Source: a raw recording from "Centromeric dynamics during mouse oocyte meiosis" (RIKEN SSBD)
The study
Confocal time-lapses of SUMO, PIAS ligases, Sgo2 and PP2A at centromeres, and of centromeric cohesion, in mouse oocytes.

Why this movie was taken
It is one of several recordings of oocytes expressing dominant-negative PIAS tethered to kinetochores through a Rec8 fragment and CENP-C. By its name, the fragment here is cleavable; other recordings use a non-cleavable version (nc). Rec8 is the meiotic cohesin subunit that separase cuts. Left panel: green is mNeonGreen on the fusion, magenta is H2B-mCherry (chromosomes), as a maximum projection of 10 planes 2.6 µm apart, so depth is lost. Right panel: transmitted light, middle plane only. Field 30 µm, 0.119 µm per pixel; 147 frames about 6.02 min apart, 0 to 879 min. The stage at the first frame is not recorded. Jumps of the whole field are probably the microscope re-centring. Images are smoothed, gamma 0.8, with one fixed contrast per channel, so a weak channel can show mostly background. Bleaching is uncorrected. Fourteen frames are missing and black. The recording was not chosen for what it shows and may be uneventful.

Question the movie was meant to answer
Not stated; presumably, where is the tethered fusion over time, and how do the chromosomes behave in an oocyte expressing it?

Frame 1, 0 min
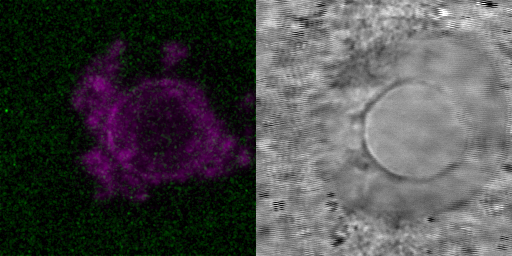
The oocyte is still in prophase I arrest, with its nucleus, the germinal vesicle, intact. Transmitted light shows the smooth nucleoplasm, set off from granular cytoplasm, around one nucleolus about 12 µm wide. H2B-mCherry chromatin rims the nucleolus and extends from it in diffuse clumps, with no separate condensed bivalents. The rim resembles the "surrounded nucleolus" state, which in other work marks transcriptionally quiet oocytes competent to mature.

Normally, CDK1 activation breaks down the germinal vesicle, homologous chromosomes condense as bivalents, and a spindle aligns them over several hours. Rec8 cohesin along the arms holds each bivalent together until separase cuts it at anaphase I. Sgo2 and PP2A protect centromeric Rec8, so sister chromatids stay paired until meiosis II. PIAS ligases attach SUMO to target proteins. Here CENP-C is meant to carry dominant-negative PIAS to kinetochores, disturbing SUMOylation there, while the Rec8 fragment should let separase release it, so its loss could report cleavage.

No mNeonGreen foci stand out from background on the chromatin, including the brighter H2B clumps, some of which may be pericentromeric heterochromatin. The fusion is probably still too scarce to detect, or not yet concentrated at centromeres; this frame cannot distinguish these.

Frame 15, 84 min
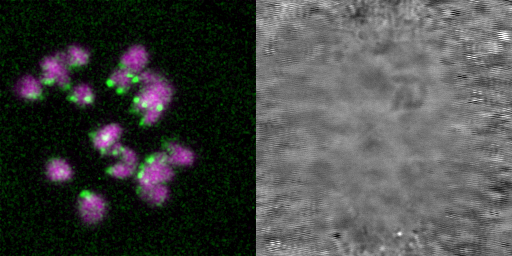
The oocyte has resumed meiosis. Between 18 and 24 min the germinal vesicle broke down: its boundary and the nucleolus vanished, while a shrunken H2B ring about half as wide still marked where the nucleolus had been; by 30 min the chromatin had drawn into one compact mass. CDK1 activation would explain both disassembly and condensation. H2B-mCherry brightened as the DNA packed. One body parted from the mass by 42-48 min, and from 54 to 84 min the rest separated into rounded chromosomes, probably bivalents, some still overlapping in projection.

The fusion is still undetected at 24 min, is on chromatin by 30 min, forms a bright cluster by 42 min, and resolves into discrete foci as the chromosomes part, consistent with centromeres that began bunched together. Its arrival within minutes of breakdown suggests that losing the envelope gave it access, or that centromeres bind it better in M phase; rising synthesis could contribute.

Many foci now face the centre of a loose ring of chromosomes. In other mouse oocytes, chromosomes are spread this way over the surface of a ball of microtubules in early prometaphase, so kinetochores are probably being drawn inward; the unlabelled spindle is not visible here. The tethered fusion has not prevented condensation or dispersal.

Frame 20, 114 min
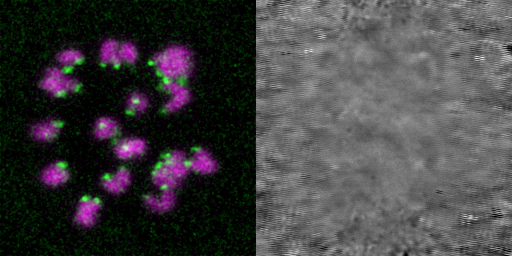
The chromosomes are still in early prometaphase, spreading slowly apart rather than aligning. Two that overlapped near the middle at 96 min are clearly separate by 114 min, and the central clearing has widened, while several others still overlap.

The inward orientation of centromeres has become clearer: around the periphery, most fusion foci sit on the side of each chromosome facing the clearing. The few chromosomes in the middle, with foci overlying their H2B, probably lie above or below it and are flattened into it by projection. This fits chromosomes carried on the surface of an unseen microtubule ball with their arms pushed outward.

Some bodies carry two foci, at both tips of a curved chromosome or about 1.5 µm apart on one inner edge. These are probably the homologous centromeres of a bivalent, both pointing inward and not yet stretched toward opposite poles. The fusion remains at centromeres, as expected if separase is still inactive; slight dimming could be bleaching or depth.

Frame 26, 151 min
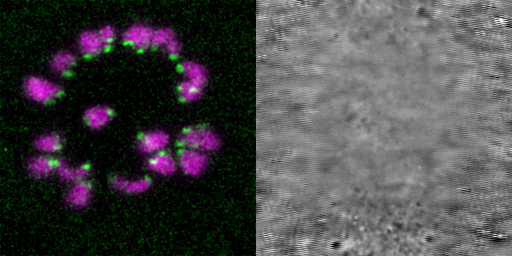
The bivalents are gathering into a more complete ring, resembling the prometaphase belt described in other mouse oocytes, where chromosomes slide over the microtubule ball toward its equator before alignment. The ring stays about 22-23 µm across while its centre empties, so this looks like redistribution rather than further expansion. A crowded body on the rim unpacks into an arc by 138 min, a small chromosome inside appears to join the rim between 138 and 151 min, and another drifts toward the rim. One clearly remains inside. Tilt of an unseen spindle could contribute to this projected pattern.

Most fusion foci still face inward. Two curved bivalents open between 120 and 132 min, their centromere-bearing tips spreading apart with the arms bowed outward. The remaining inner bivalent now shows foci at opposite ends, about 3 µm apart; this could be early stretching toward opposite poles, or rotation into side view. The persistent foci give no sign that the fusion has been released, and no metaphase plate has formed.

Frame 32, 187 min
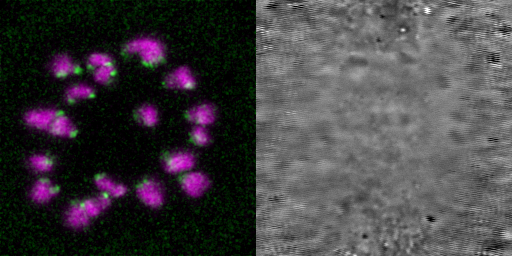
The bivalents are still moving around in prometaphase, and the belt is not yet closing into a metaphase plate. One inner bivalent drifts outward and abuts or overlaps the rim by 187 min, while a smaller one leaves the opposite rim from about 163 min and moves several micrometres inward. With the ring still about 22-23 µm across, this exchange fits bivalents sliding over an unseen microtubule ball on weak, changing attachments; tilt of the ball could add to it.

The departing bivalent came from a curved body that separated into two. Because it carries two foci of its own at 163-175 min, the curved body was probably two overlapping bivalents rather than one splitting into homologues. The formerly inner bivalent loses its clear pair of opposed foci by 163 min, so the earlier hint of stretching more likely reflected rotation.

The fusion persists at many centromeres, mostly facing inward. Foci are fainter on some bivalents, but bleaching or depth could explain this, and no homologues have visibly separated.

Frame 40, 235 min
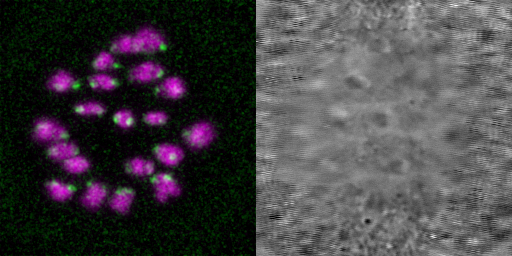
The bivalents remain in prometaphase, but some now show early signs of bipolar orientation. A small bivalent leaves the rim and joins the inner one between 187 and 211 min, while another drifts inward from the opposite side, giving a row of three across the former clearing. Two of these are elongated along roughly the same axis, with fusion foci toward opposite ends, and several bivalents nearer the rim look similar by 235 min. Homologous centromeres are probably being pulled toward opposite sides as the unseen microtubule ball becomes bipolar, though rotation could contribute because individual foci vary between frames.

Many peripheral bivalents still have inward-facing foci, so this orientation is not shared by all. The inward movements also weaken the earlier reading of a steadily completing prometaphase belt.

By 235 min about 20 bodies can be counted, matching the 20 bivalents of a mouse oocyte. With fusion still at centromeres, nothing suggests homologue separation or separase activity.

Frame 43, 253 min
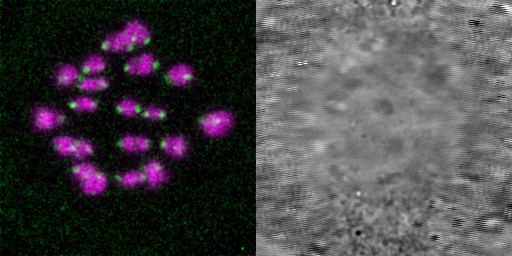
The bivalents are turning toward a shared spindle axis, strengthening the sign of bipolar orientation. By 253 min about eight, mostly inside the cluster, are elongated nearly in parallel, with fusion foci toward opposite ends. One on the rim shows the change: at 235 min its foci sit together on the inward side, by 241 min it has stretched along the axis, and by 253 min it carries foci at both ends. Its homologous kinetochores are probably being pulled toward opposite poles of the unseen spindle. A shared direction sustained across frames makes random rotation less likely.

Nearby rim bivalents crowd inward, perhaps toward a future equator, but there is no plate. One bivalent instead moves about 2 µm outward along the axis; it and one at the opposite end lack clear end-to-end foci, so they may lie near the poles, not yet bi-oriented.

Even a two-lobed bivalent stays joined, and the fusion persists at centromeres, so nothing yet suggests separase cleavage.

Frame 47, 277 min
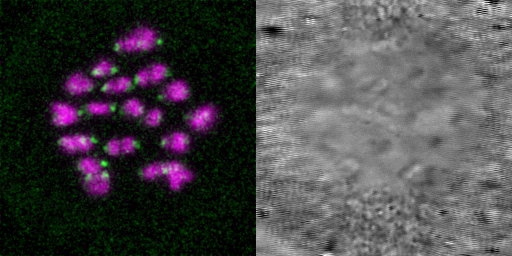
The bivalents are starting to congress along the emerging spindle axis. The cluster shortens along it from about 23 to 19-20 µm, nearly all after 259 min, while its width stays about 20 µm. The bivalents at both ends move inward by roughly 1.5-2 µm, reversing the earlier outward excursion, as expected if kinetochore and chromosome-arm forces are moving them from near the poles toward the equator. Tilt could shorten the projection, but several elongated bivalents do not shorten with it.

Bi-orientation is also spreading: a small bivalent shows fusion foci at both ends from 259 min, and a two-lobed one near the rim by 277 min. Another keeps its end-to-end foci as a gap sharpens between its H2B lobes, so tension is probably growing while its homologues remain paired. Two central bivalents look rounder with less distinct foci, so some attachments may still be changing.

No plate has formed, and centromeric fusion persists without homologue separation, giving no sign of separase activity.

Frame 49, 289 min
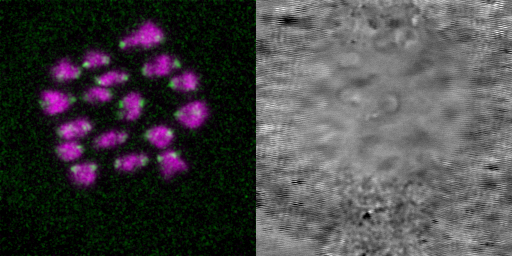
Congression has paused while the bivalents keep rearranging. The cluster stays about 19-20 µm long along the presumed spindle axis, so the earlier inward step has not continued into a plate. Some bivalents shift inward relative to their neighbours, but a group near the opposite end moves outward by 1-2 µm, which suggests forces that are not yet balanced.

Two overlapping pairs near the rim come apart into whole bivalents. One of these now carries fusion foci at both ends along the axis. Two others hold paired foci about 2 µm apart along the axis on their inward edge, arms outward; they may already be bi-oriented on the spindle surface. A central body gains opposed foci, though it may be two bivalents overlapping.

Bi-orientation is not advancing everywhere: one elongated bivalent loses clear end foci, through rotation, depth or changing attachment. The two-lobed bivalent also loses its sharp gap, weakening the earlier inference of growing tension there. The fusion persists at centromeres, with no homologue separation.

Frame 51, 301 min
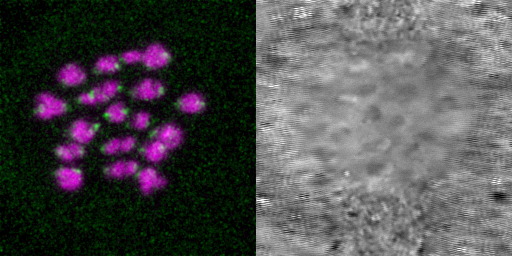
The oocyte is still in prometaphase: its bivalents keep shuffling relative to one another, and no plate has formed. The cluster stays about 20 µm long along the presumed spindle axis but narrows across it from about 19.5 to 18 µm, mostly because one flank moves inward. The microtubule ball may be narrowing as it becomes bipolar, although tilt could do the same.

The central body with opposed fusion foci gives way to a rounded body that keeps a focus at each end and a small neighbour, so it was probably two overlapping bivalents, as suspected. The long body on the flank likewise resolves into a large and a small bivalent, while other neighbours now overlap. Such comings and goings do not indicate homologue separation.

Bi-orientation holds in part. A few bodies keep end-to-end foci, and some elongated ones again show two H2B lobes without lengthening much, so rising tension remains unproven. Other foci are faint, but centromeric fusion persists overall, with no sign of separase cleavage.

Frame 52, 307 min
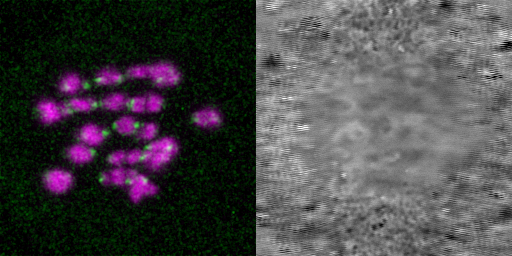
The bivalents are lining up in rows along the spindle axis, as expected if the microtubule ball is becoming a bipolar barrel. The cluster narrows across the axis from about 18 to 16.5 µm, and the rows turn more parallel. Tilt could add to the narrowing.

End-to-end orientation is clearer: several bivalents, mostly inside the cluster, carry fusion foci at opposite ends along the axis. On a few, a focus sits just beyond the main H2B body, probably a centromere drawn out by its kinetochore fibre. One inner bivalent has a sharp gap between its lobes, while another near the flank loses its lobes, so tension is still uneven.

Congression is not complete: an isolated bivalent moves about 1.5 µm farther out along the axis, and one at the opposite end also shifts outward. The long inner body separates into two, but because one part bears foci at both ends, these are probably overlapping bivalents rather than parting homologues. The fusion persists, with no sign of its cleavage.

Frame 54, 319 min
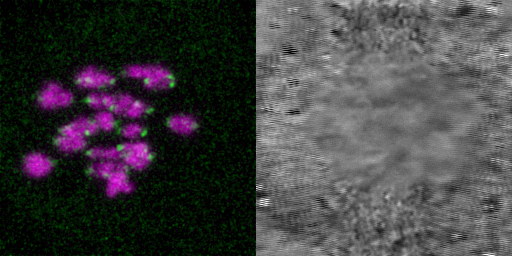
The oocyte is resuming congression while its whole chromosome array turns. The rows tilt together by roughly 10-15° in the plane, suggesting that the unseen spindle itself is rotating. Around them, transmitted light shows a smooth, organelle-poor zone longer along the presumed spindle axis, as expected of a spindle that excludes granules.

The isolated bivalent keeps its distance from its nearest inner neighbour until 313 min, then moves about 1.5 µm inward by 319 min, reversing its earlier outward excursion. One long inner row shortens from about 11 to 8 µm, and a nearby pair closes up with a central bivalent. Forces toward the equator therefore seem to be gaining, although tilt could contribute. Another outlying bivalent stays out, and no plate has formed.

Several bivalents show fusion foci at opposite ends, including one on the upper flank that is clearer by 319 min, consistent with bi-orientation. The persistent centromeric fusion and lack of homologue separation still give no sign of separase cleavage.

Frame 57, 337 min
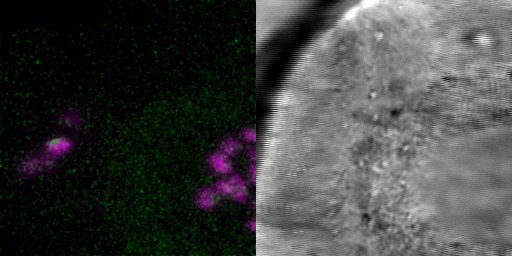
The oocyte appears to enter anaphase I abruptly, without having formed a metaphase plate. At 325 min the chromosomes still form a cluster about 20 µm long. By 331 min roughly 35-40 smaller bodies are scattered over about 27 µm along the spindle axis. That near-doubling fits 20 bivalents parting into 40 homologues, sister chromatids still paired, and is too large for overlapping bivalents coming apart. In each half of the array about four-fifths of the fusion foci sit on the poleward side of their chromosome, as expected when centromeres lead. Separase cutting arm cohesin is the likely cause.

About five hours after germinal vesicle breakdown is early: other mouse oocytes divide at about eight hours (PMC12436617), and five other oocytes in this dataset, with cleavable or non-cleavable fusion, do so after about 6-7 hours, so dominant-negative PIAS alone does not explain it. The checkpoint may have been weak; mouse oocytes also tolerate a few misaligned bivalents (PMC3898714).

The foci are softer and dimmer, but this continues a fade under way since early prometaphase, so it is weak evidence for cleavage of the fusion.

At 337 min re-centring cuts off much of the array. Part of it remains in the organelle-poor spindle zone, about 14 µm from a few faint bodies nearer the cortex, one keeping fusion. They are probably the two segregating sets, as in the other recordings, but neither is seen whole.

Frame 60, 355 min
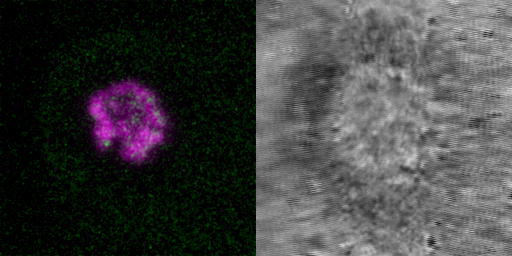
The oocyte is probably passing from anaphase I into telophase I, as chromosomes in the remaining group draw together near one spindle pole. At 343 min they still show as separate bodies in an open cluster about 12 µm across, partly beyond the field edge; by 355 min they have packed into a notched, nearly continuous ring about 9-10 µm wide. In other mouse oocytes, a segregated set seen end-on can form such a ring, with arms compacting as the spindle shortens. The smooth zone has given way to finer-textured cytoplasm over the chromatin, so the spindle may be reorganising, although a focus change could contribute.

The faint bodies nearer the cortex are gone from view by 343 min. Once the remaining group is whole in the field, at 349-355 min, its total H2B-mCherry is about half that of the full array at 331 min. The same halving occurs in other recordings where two sets are seen to part. This favours one segregated set here with its partner out of the field, over a failed division or two sets projected onto each other; polar-body extrusion itself is not visible.

Weak fusion foci persist on the chromatin at about half their strength before anaphase. Oocytes with the non-cleavable fusion lose nearly as much at this stage, so the dimming does not show release; crowding, depth, bleaching or loss from centromeres could explain it. The remaining foci argue against complete cleavage of the Rec8 fragment.

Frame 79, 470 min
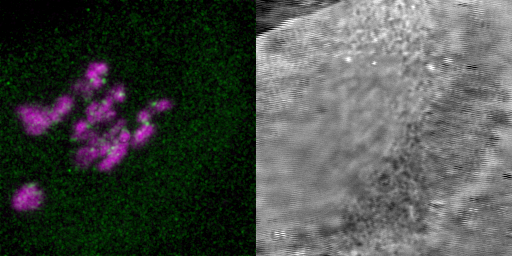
The oocyte has probably gone from telophase I into prometaphase of meiosis II. The chromosomes close their ring into a compact mass about 10 µm by 8 µm that lasts to at least 409 min, begin to loosen by 421 min, and by 433 min form an open ring of clumps spanning about 18 µm. In other mouse oocytes, a clumped interkinesis of about 40 minutes follows anaphase I, and chromosomes then individualise in prometaphase II (PMC6680117). By 458-470 min they spread over about 21 µm, and many are elongated roughly in parallel, but there is no plate, and one chromatin body lies about 9 µm from the rest. A large organelle-poor zone now extends to the cell edge, consistent with a spindle near the cortex.

The fusion forms sharper foci again, some paired, about a third brighter than at 439-445 min but still well below meiosis I. Diffuse mNeonGreen in the cytoplasm also rises by about half from 439 to 470 min. Fresh fusion may be accumulating and loading after separase was shut off, while survival of uncut protein or a change in depth is equally possible. The cytoplasm also brightens with the non-cleavable fusion, so released fragment is not required.

No polar body is evident, but faint chromatin at the field edge at 433 min could be the other segregated set. With H2B-mCherry still near half its level before anaphase, redispersal after a failed division is less likely.

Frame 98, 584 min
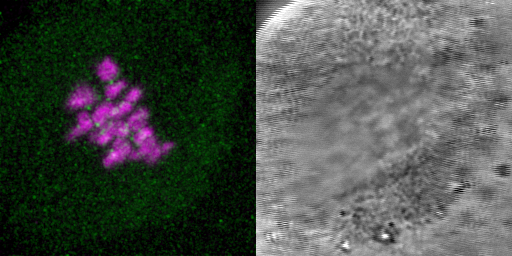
The oocyte is still in prometaphase, probably of meiosis II, gathering its chromosomes across the spindle without completing a metaphase plate. By 488 min they draw into a ragged band about 16 µm long, and the outlying chromatin is no longer separate; it may have rejoined the group or left the field. The band loosens by 548 min, then tightens by 584 min to about 13 µm across the presumed spindle and 9 µm along it. This back-and-forth suggests attachments are still being corrected, although spindle rotation may contribute. In other mouse oocytes, congression in meiosis II takes about 70 minutes (PMC6680117); here it is unfinished some 150 minutes after the chromosomes reopened.

From 566 min many chromosomes are elongated in parallel with the long axis of an oval organelle-poor zone, strengthening the case for a bipolar spindle. Granular cytoplasm now lies between this zone and the visible cell edge, but the chromosomes are only about 7 µm from that edge in projection, so the spindle is still near the cortex.

The fusion remains as small foci, several between chromosomes or on their inward ends, as expected if sister centromeres face the equator with arms outward. Foci hold roughly steady, but they stand out less because diffuse mNeonGreen in the cytoplasm has about doubled since 439 min, probably through continued synthesis or a change in depth.

Total H2B-mCherry stays well below its level before anaphase, as expected of one segregated set, although no polar body is visible.

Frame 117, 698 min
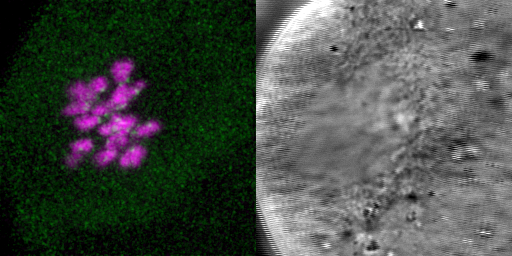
The chromosomes remain scattered across the spindle without forming a plate, probably still in prometaphase II. Individual attachments still seem unstable: one chromosome stands about 3-4 µm beyond its neighbours at 662 min, but none is that isolated at 680 min. A curved, crowded flank at 638-662 min also opens into separate bodies. By 698 min the array is about as broad as at 584 min, so this is reshuffling without net congression.

Most chromosomes stay roughly parallel, as on a bipolar spindle, and several carry fusion foci at their inward ends, including the outlier. Because mouse centromeres lie near chromosome ends, this fits paired sisters held toward the equator with arms trailing outward.

Roughly 14-17 bodies can be distinguished, with overlaps. This is nearer 20 than 40, favouring completed homologue segregation over the failed division considered earlier, although projection may hide others and no polar body is visible. The faint fusion persists, with no sign of sister separation.

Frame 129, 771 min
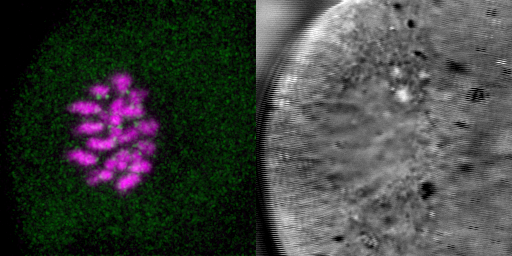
The oocyte is bringing its chromosomes into a more regular, bipolar arrangement, probably in late prometaphase II, still without a tight metaphase plate. From 735 min, and most clearly from 747 min, one flank forms a row of parallel chromosomes, with fusion foci at several inward ends and arms pointing outward. Many other foci lie between the flanks, as expected if centromeres are held near the equator while the arms splay poleward. In anaphase, centromeres would normally lead toward the poles, so this arrangement argues against sister separation.

Corrections continue: a chromosome set apart at 710 min is back near its neighbours by 735 min, and another, displaced along the axis at 747-759 min, rejoins by 771 min. The array still spans about 10-11 µm along the axis.

One small chromosome carries two foci about 1 µm apart along the axis at 771 min, probably bi-oriented sisters still joined. About 18-20 bodies are now distinguishable, strengthening the case for completed homologue segregation. The fusion remains faint but centromeric.

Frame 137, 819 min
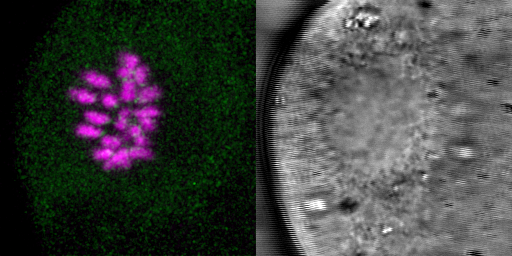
The oocyte is still in late prometaphase II, and its chromosomes keep exchanging places without tightening into a plate. The array remains about 11 µm along the spindle axis and 14 µm across it, so 48 minutes of movement bring no net congression.

One flank changes order repeatedly. A chromosome stands out from its neighbours until 801 min; by 813 min others sit beside it, forming a row of about five parallel bodies. Because these neighbours lie farther out than before, alignment here is not movement toward the equator. By 819 min several chromosomes crowd together at one end of the array, so the row is already partly rearranged. Attachments or poleward and polar-ejection forces probably remain unbalanced.

A gap opens behind the flank, but its chromosomes still carry fusion foci at inward ends with arms outward, opposite to anaphase. The small chromosome's paired foci stay about 1 µm apart to 777 min, then become hard to follow. About 20 bodies at 813 min again support homologue segregation; the faint centromeric fusion shows no clear loss.

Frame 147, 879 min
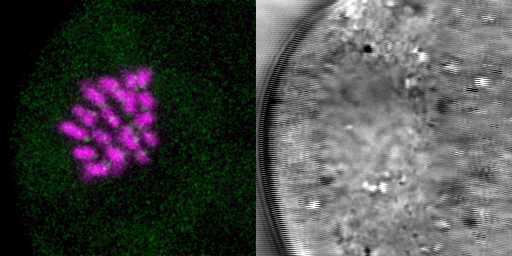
The oocyte ends the recording still in probable late prometaphase II, its whole chromosome array having turned without tightening into a plate. Chromosome axes swing by roughly 25-30°, mostly between 819 and 831 min, and the array's long dimension follows the same way more slowly, by about 20-25° by 861-873 min, so the unseen spindle has probably rotated. The chromosomes are not perfectly parallel but fan slightly, and the array remains about 11 µm along the presumed axis. It lies about 5 µm from the edge of the cytoplasm in projection, as expected of a spindle near the cortex.

Local corrections continue within it: a chromosome at one end protrudes at 867 min but is back among its neighbours by 879 min. Flank chromosomes still carry faint fusion foci at inward ends, with arms outward and about 20 bodies visible, so sisters show no sign of separating.

In other mouse oocytes, cytostatic factor holds metaphase II, which could explain the missing anaphase, but not the missing plate about nine hours after probable anaphase I, when congression normally takes about 70 minutes (PMC6680117). Dominant-negative PIAS may disturb kinetochore attachment, but other oocytes here expressing the cleavable or non-cleavable fusion gather into a narrower late plate, so it does not prevent alignment by itself; imaging stress or poor maturation could contribute. Persistent fusion leaves complete cleavage undemonstrated.

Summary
The oocyte completes much of meiosis but never forms a tight metaphase plate. It starts in prophase I arrest; germinal vesicle breakdown between 18 and 24 min and condensation follow, as CDK1 activation would cause, and the fusion is on chromatin by 30 min. By 84 min, rounded chromosomes spread into a ring with centromeric foci facing inward, probably carried on an unseen microtubule ball. From 235 to 319 min, bivalents increasingly show foci at opposite ends along a shared axis, consistent with kinetochores being pulled toward opposite poles, but congression keeps stalling.

Between 325 and 331 min, about 20 bivalents become roughly 35-40 bodies over about 27 µm, with most fusion foci on their poleward sides: probably homologues parting in anaphase I after separase cuts arm cohesin. The remaining visible set holds about half the earlier H2B-mCherry, so its partner probably left the field. It compacts by 355 min and reopens by 433 min. From 470 to 879 min, chromosomes reshuffle on a probable meiosis II spindle near the cortex, with about 20 bodies late on and no sister separation. Polar-body extrusion itself is not seen.

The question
The movie answers this partly. The fusion is undetected through 24 min, marks centromeres through prometaphase I while slowly fading, falls to about half around probable anaphase I (325-355 min), recovers modestly by 470 min, and remains faintly at many inward chromosome ends at 879 min. Diffuse mNeonGreen in the cytoplasm about doubles after 439 min. The chromosomes condense, bi-orient in part and probably segregate, but align poorly in both divisions. By the order in its name, mNeonGreen and PIAS lie on the far side of the Rec8 fragment from CENP-C, so cleavage should remove them. Yet two oocytes with the non-cleavable fusion dim nearly as much at anaphase I, so the dimming does not demonstrate cleavage; bleaching, depth, crowding and new loading also confound it. Other oocytes with either fusion make better plates and divide later, so poor alignment here may belong to this oocyte. Blaming dominant-negative PIAS still needs an inactive ligase and uninjected oocytes.

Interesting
1. Homologues probably separate without a plate, about five hours after breakdown (325-331 min), against about 6-7 hours in five other oocytes of this dataset and about eight elsewhere (PMC12436617). The checkpoint may be weak, or arm cohesin may fail without separase; mouse oocytes also tolerate a few misaligned bivalents (PMC3898714). I am fairly confident of separation, not of its cause. A separase sensor, Mad2 imaging and separase inhibition would distinguish these.

2. Fusion foci halve around probable anaphase I and persist, as cytoplasmic fusion rises later. This could mean partial release followed by reloading, or uncut protein that simply binds less. Confidence is low because the non-cleavable fusion behaves similarly. Photoconverting the fusion before anaphase would separate old from new protein; a second tag on the CENP-C side would give a ratio that reports cutting.

3. Probable meiosis II chromosomes keep exchanging places for about seven hours, with many centromeres inward and arms outward (470-879 min), although congression in meiosis II usually takes about 70 minutes (PMC6680117). Attachments may be over-corrected, or poleward and polar-ejection forces unbalanced. I am confident of the missing tight plate, unsure of the mechanism. Labelling microtubules, testing cold-stable attachments and mildly inhibiting Aurora B/C, with controls, would help.

